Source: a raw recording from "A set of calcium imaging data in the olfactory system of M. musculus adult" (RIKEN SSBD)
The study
In vivo two-photon GCaMP imaging of the adult mouse olfactory system, from sensory neurons to mitral/tufted cells, comparing activity during nasal airflow (natural breathing, artificial sniffing or continuous flow) and during odors at several dilutions.

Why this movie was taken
It is one trial of a series with valeraldehyde/amyl acetate mixtures under periodic or continuous airflow. It shows olfactory bulb mitral/tufted cells, inferred to be dendrites in glomeruli; GCaMP variant not recorded. From the file label, the odor is 'VALaa' 1:100000 (proportions unknown), with one artificial sniff per 0.6 s (also inferred). Both panels show the same 509 x 24 µm strip, about 0.66 µm per displayed pixel. Top: gray fluorescence, lightly smoothed. Bottom: dF/F against the mean of 41-46 s, 4 µm blur: black no change, red +30%, yellow +80%, white +150% or more, blue -25%, cyan -50%. The 188 frames, 0.106 s apart (each the mean of 3 scans), cover 41.0-60.8 s of a 315 s recording. Stimulus times are not recorded; the first of six odor presentations is inferred to start near 48 s. No motion or bleaching correction; detector offset not subtracted, so dF/F sizes are approximate.

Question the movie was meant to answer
Does mitral/tufted cell fluorescence change with the artificial sniffs or around the inferred odor time, and if so where along the strip, when and in which direction?

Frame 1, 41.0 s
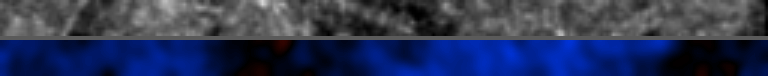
Mitral and tufted cells are the output neurons of the olfactory bulb, and their apical dendrites branch into tufts inside glomeruli. There the dendrites receive glutamate from sensory axons that share one odorant receptor, while periglomerular and granule cell inhibition shapes the output. Spikes and synaptic depolarization admit calcium, so GCaMP fluorescence follows activity with a lag of tenths of a second. Earlier work shows that some sensory neurons also respond to the mechanical force of airflow, so even odorless sniffs can drive the bulb rhythmically. This trial probes how that airflow rhythm, at an inferred 0.6 s per sniff, interacts with a dilute valeraldehyde/amyl acetate mixture expected near 48 s.

The dendrites are now in the pre-odor state, with finely textured neuropil on both sides of a darker region that may be a gap between glomeruli or a vessel. Calcium is below its 41-46 s mean along most of the strip, most clearly across the darker region's far side and the neuropil beyond it. Two stretches, one just before the darker region and one at the far end, sit near their mean. This uneven dip could be the trough between sniff-driven transients, but one frame cannot separate that from slow drift or tissue movement.

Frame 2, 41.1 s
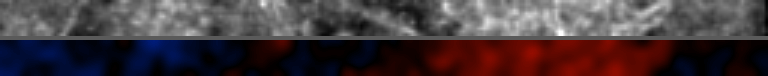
Mitral and tufted dendrites in the neuropil beyond the darker region have probably just been excited together. Within about 0.1 s, GCaMP fluorescence there swings from about 14% below its mean to about 11% above it across roughly 160 µm. That is wide for one mouse glomerulus (median effective diameter near 78 µm, PMC12686850), so this may be a large one or two neighbours. So fast and shared a rise fits a volley of sensory-axon glutamate, with dendritic depolarization and spikes admitting calcium through voltage-gated channels.

The response is spatially selective: dendrites on the near side stay mostly below their mean, and the far end barely changes. Glomeruli receiving different receptor types could differ this way in airflow sensitivity or timing. The fine dendritic texture brightens largely in place, and the change stops abruptly at the far border, which makes the slow drift or tissue movement considered earlier less likely here. Because this precedes the inferred odor time, an airflow-driven transient is plausible, but only repetition near 0.6 s would tie it to sniffing.

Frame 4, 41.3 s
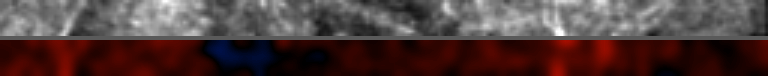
The excitation now looks like a sequence across glomeruli. Near-side dendrites, below their mean at 41.1 s, rise above it about 0.1 s later and reach roughly 8-10% up, while the neuropil beyond the darker region peaks around 41.2 s and has already lost nearly half of its rise. The earlier contrast between the two sides was therefore at least partly a difference in timing rather than near-side insensitivity. Sensory inputs with different airflow latencies, or local differences in inhibition, could stagger the glomeruli this way.

Dendrites just before the darker region do not join in: they were near their mean in the initial dip and are now at most a few percent below it. They may belong to a glomerulus with little airflow drive, or inhibition from active neighbours may cancel theirs.

The narrow bands over two bright processes could reflect slight tissue displacement, so movement may contribute a little. One cycle cannot yet establish a 0.6 s rhythm.

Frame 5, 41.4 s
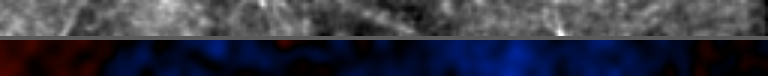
Calcium in most of the mitral and tufted dendrites is now falling toward a trough, about 0.3 s after the rise at 41.1 s. Fluorescence beyond the darker region drops from about 8% above its mean to about 7% below it within one frame. Falling sensory glutamate release, helped by periglomerular inhibition, could end the excitation this way, while pumps and buffers clear the calcium.

Dendrites over roughly the first 60 µm of the near side stay about 5% above their mean while the adjoining neuropil drops about 3% below. This supports staggered timing, with a boundary that may separate two glomeruli.

The fall is steep for the slower GCaMP variants, and some fine processes in the darker region look sharper than at 41.3 s, so a small focal shift may add to it. Sideways displacement is a poor explanation, because the dendritic texture stays in register to within a few tenths of a micrometre. A renewed rise near 41.7 s would fit the sniff period.

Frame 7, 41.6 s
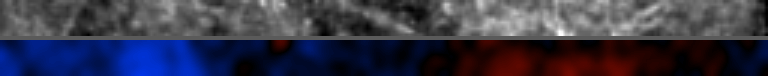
The far-side mitral and tufted dendrites have entered a second cycle. Their calcium signal, already low at 41.4 s, sinks to about 18% below its mean at 41.5 s, then climbs to about 5% above it one frame later. This rise covers nearly the same neuropil as the one at 41.1 s and follows it by about 0.5 s, close to the inferred 0.6 s sniff given the 0.1 s sampling. A repeated volley of airflow-driven sensory glutamate is therefore more plausible, though two rises do not prove a rhythm.

Near-side dendrites again lag: their first 60 µm or so now falls about 11% below the mean, and the adjoining neuropil reaches its low of about 16% below. Different input latencies or local inhibition could keep this order, because one side rises while the other still falls.

The process crossing the darker region blurs then resharpens, so a small rhythmic focal shift may add to the signal. It could not by itself easily drive the two sides in opposite directions.

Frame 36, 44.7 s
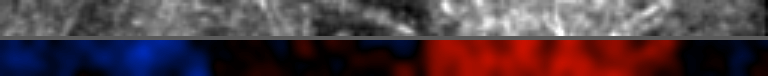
Mitral and tufted dendrites are still cycling before the inferred odor time, with no clear change in state since 41.6 s. Far-side calcium peaks near 44.2 s, bottoms out around 44.5 s at about 19% below its mean, and is about 18% above it by 44.7 s. Low points at 41.5 and 44.5 s fit five 0.6 s cycles, strengthening the case for sniff-locked sensory input. Peaks vary from about 11 to 22% between cycles, so the drive or the sampled phase is not constant.

Near-side dendrites keep their lag of about 0.1 s, still high at 44.4 s when the far side has dropped below its mean. The neuropil between is only weakly modulated. Different airflow latencies or local inhibition could set this order.

The near side keeps common timing over about 135 µm but varies in strength as two units: near 43.7 s the stretch beyond 60 µm rises about 15%, while the first 55 µm rises only 2-4%. That independence supports two glomeruli with a border near 60 µm. The changes end at fixed borders while texture stays in place, which favors glomerular activity over bulk movement.

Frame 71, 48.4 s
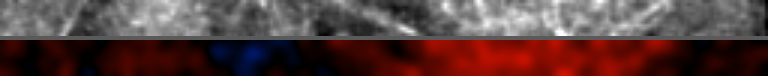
The mitral and tufted dendrites keep cycling with the airflow and show no clear odor response up to 48.4 s, although the inferred onset near 48 s has just passed. The far side bottoms out around 48.1 s, six 0.6 s periods after its 44.5 s trough, and again swings from about 17% below its mean to 17% above. Its peaks were only 9-13% between 45.3 and 47.1 s, so sniff-driven excitation waned and recovered before any odor effect could be expected. The near side still lags by about 0.1 s, and its modest rise now, against its dip at 44.7 s, reflects phase.

Odor may not have arrived, or its receptor-driven glutamate may not yet have built up.

Far-side calcium rises over about 0.2 s but falls over 0.3-0.4 s, as expected of brief calcium entry followed by slower clearance. Neuropil just before the darker region follows its own course: it rose about 9% for a few frames near 45.9 s and has since stayed slightly below its mean. It may be a separate glomerulus with little airflow drive, although lateral inhibition or drift could also hold it down.

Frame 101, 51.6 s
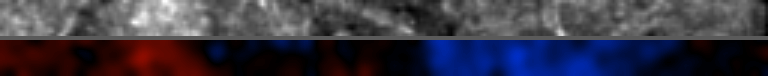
Odor has most likely just excited one glomerulus, and it did so briefly. Mitral and tufted dendrites in the first 55-60 µm of the near side jump at 48.8 s from about their mean to 40% above it, reach about 65% at 48.9-49.0 s, sink to 8% by 49.4 s, peak again at about 53% near 49.6 s, and are back below their mean by 50.0 s. This is about five times their usual sniff-driven rise, as expected if odorant receptors feeding this glomerulus bind the mixture. Two surges one sniff period apart suggest a fresh odor volley with each sniff, though pulsed odor delivery would look the same.

The adjoining dendrites, about 60-135 µm along, do the opposite. They miss two upswings, staying 5-18% below their mean from 49.0 to 50.0 s, then rise normally by 50.3 s. Their border with the excited stretch is sharp, so lateral inhibition of a neighbouring glomerulus is likely; short-axon cells can carry it (PMC6565375). Neuropil beyond them brightens about 6% at 50.0-50.1 s.

The far side keeps its 0.6 s rhythm without a comparable response; its peak drops from 18% at 49.6 s to 7% at 50.1 s. The excited dendrites then undershoot to about 17% below their mean and regain their usual peaks only by 51.5 s, perhaps from adaptation or inhibition.

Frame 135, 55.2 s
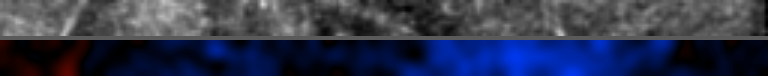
The mitral and tufted dendrites are back to cycling with the airflow, and no second odor response follows the one at 48.8-49.9 s. Far-side calcium bottoms out near 54.7 s, six 0.6 s periods after the 51.1 s trough. It jumps within one frame at 54.9 s, peaks about 6% above its mean at 55.0 s, and is about 14% below and still falling at 55.2 s.

Far-side peaks now stay at about 6-13%, against 14-22% in the first seconds, while troughs are as deep or deeper. Adaptation of airflow-driven input or inhibition could lower the peaks, but so could slow drift or bleaching.

The dendrites that answered the odor recover gradually. Averaged over a cycle, the first 35 µm was about 10% below its mean just after the response, about 6% below near 52 s, and within a few percent of it by 55 s. Slow relief from adaptation or inhibition would fit. This stretch is still slightly above its mean at 55.2 s when its neighbour has dropped below, so the two units also differ a little in timing within their shared 0.1 s lag behind the far side.

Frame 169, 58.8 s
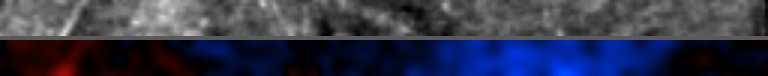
The mitral and tufted dendrites remain in the same airflow-locked state, with no further odor response. Far-side calcium bottoms out near 58.3 s, six 0.6 s periods after the 54.7 s trough, so the rhythm has held its timing.

Its peaks stay at about 7-11% above the mean, including 11% at 58.5 s, so they have settled at a lower level than the 14-22% of the first seconds rather than continuing to fall. Troughs reach 20-23% below. Slow drift, bleaching or a lasting change in airflow-driven input remains possible.

Near-side dendrites still peak 0.1-0.2 s later. The stretch beyond 60 µm rises by 58.6 s, but the first 35 µm or so only by 58.7 s, consistent with two units whose timing differs slightly. The first stretch again cycles around a level only a few percent below its mean, so the depression after its odor response has largely passed. Neuropil just before the darker region is slightly low in this cycle. The darker region brightens as its process sharpens, so a focal shift or out-of-focus light may contribute there.

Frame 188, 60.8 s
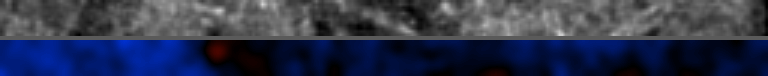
The mitral and tufted dendrites remain airflow-locked to the end, with no second odor response. Far-side calcium bottoms out near 60.7 s, four 0.6 s periods after the 58.3 s trough, and has begun to rise by 60.8 s while near-side calcium is still sinking. These opposite directions favor staggered glomerular input over bulk movement.

In the cycle just finished, far-side dendrites peaked near 60.4 s at about 14% above their mean, the strongest peak of the last few cycles, and near-side dendrites about 0.1 s later at 3-7%. The preceding two far-side peaks were only 7-9%, so one stronger cycle does not show that the earlier, larger responses have returned.

Neuropil about 135-185 µm along, before the darker region, runs on its own slow course: it climbs from slightly low to about 5% above its mean near 59.6 s and stays at or slightly above it through 60.2 s, across both phases of its neighbours' cycles. That points to irregular activity of a separate glomerulus more than to release from inhibition at each sniff, although a focal shift is not excluded.

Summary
Mitral and tufted cells extend dendrites into glomeruli, where sensory axons excite them with glutamate and local interneurons restrain them. GCaMP reports the resulting calcium. Throughout the movie most of these dendrites cycled every 0.6 s. Far-side calcium rose over about 0.2 s and fell over 0.3-0.4 s, and near-side dendrites followed about 0.1 s later. In a companion trial with continuous airflow this rhythm is almost absent, so airflow-driven sensory volleys probably pace it.

From 48.8 to 49.9 s, dendrites in the first 55-60 µm gave a much larger response: two surges, to about 65% and 53% above their mean, 0.6 s apart. Dendrites at about 60-135 µm meanwhile missed two upswings and stayed 5-18% below their mean until 50.0 s. The excited stretch then ran about 10% low and largely recovered by about 55 s. No second response followed.

Far-side peaks fell from 14-22% in the first seconds to about 6-14% after 50 s, with slightly deeper troughs. The far end hardly drifted, so uniform bleaching is not the whole explanation; drift, adaptation and inhibition remain possible.

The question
Yes, to both parts. With the sniffs, fluorescence oscillates before and after 48 s. The strongest rhythm is about 285-450 µm along the strip, from about 20% below to 10-20% above the mean (low at 41.5 and 55.3 s, high at 44.7 s); the first 135 µm cycles more weakly and later. The darker region and far end change little.

Around the inferred odor time, the first 55-60 µm rises strongly at 48.8 s, about five times its sniff-driven rise, while the adjoining stretch to 135 µm goes down. Neuropil at about 138-185 µm rises about 6% at 50.0 s, as the response ends. The far side shows no comparable response: its peaks of 17-18% at 48.9-49.6 s match that at 48.3 s, although the next peak is only 7%.

The response is probably to odor, because both companion trials show it once at the same site, at 48.8 s with continuous airflow and at 42.8 s in the other periodic trial. Odor onset was itself inferred from such signals and is not an independent check. Sideways movement locked to the sniff is below about 0.1 µm, but a focal shift cannot be excluded.

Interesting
1. Excitation of one glomerulus coincides with suppression next door. Short-axon cells carry inhibition between glomeruli (PMC6565375), and in other mouse recordings suppression grows with excitation elsewhere in the field (PMC11908152). With continuous airflow the neighbour barely falls, so inhibition may mainly cancel its sniff-driven input. I am confident of the opposite signs, moderately of the cause. Local GABA-receptor block, or silencing the excited glomerulus, would test it.

2. The two odor surges are one sniff apart, yet they also appear with continuous airflow. The odor itself may therefore be pulsed, and the sniff need not create the pairing. Recording the odor at the nose with a photoionization detector would decide.

3. The near side holds two units that meet near 60 µm. They share sniff timing, but their cycle-to-cycle variations are independent before any odor response, and they answer the odor in opposite directions. Two glomeruli are likely; anatomical labelling would confirm it.

4. Far-side dendrites lead near-side dendrites by about 0.1 s. Airflow input latency may differ between glomeruli, or inhibition may delay one. I am confident of the lag, not its cause. Faster imaging of sensory axons with recorded airflow would test this.

5. Neuropil at about 138-185 µm rises in irregular bouts (45.9, 54.3, 59.6 s) and near the end of the odor response in all three trials. It may be another glomerulus with an off-response, but one presentation per trial keeps confidence low. The later presentations would show whether it repeats.

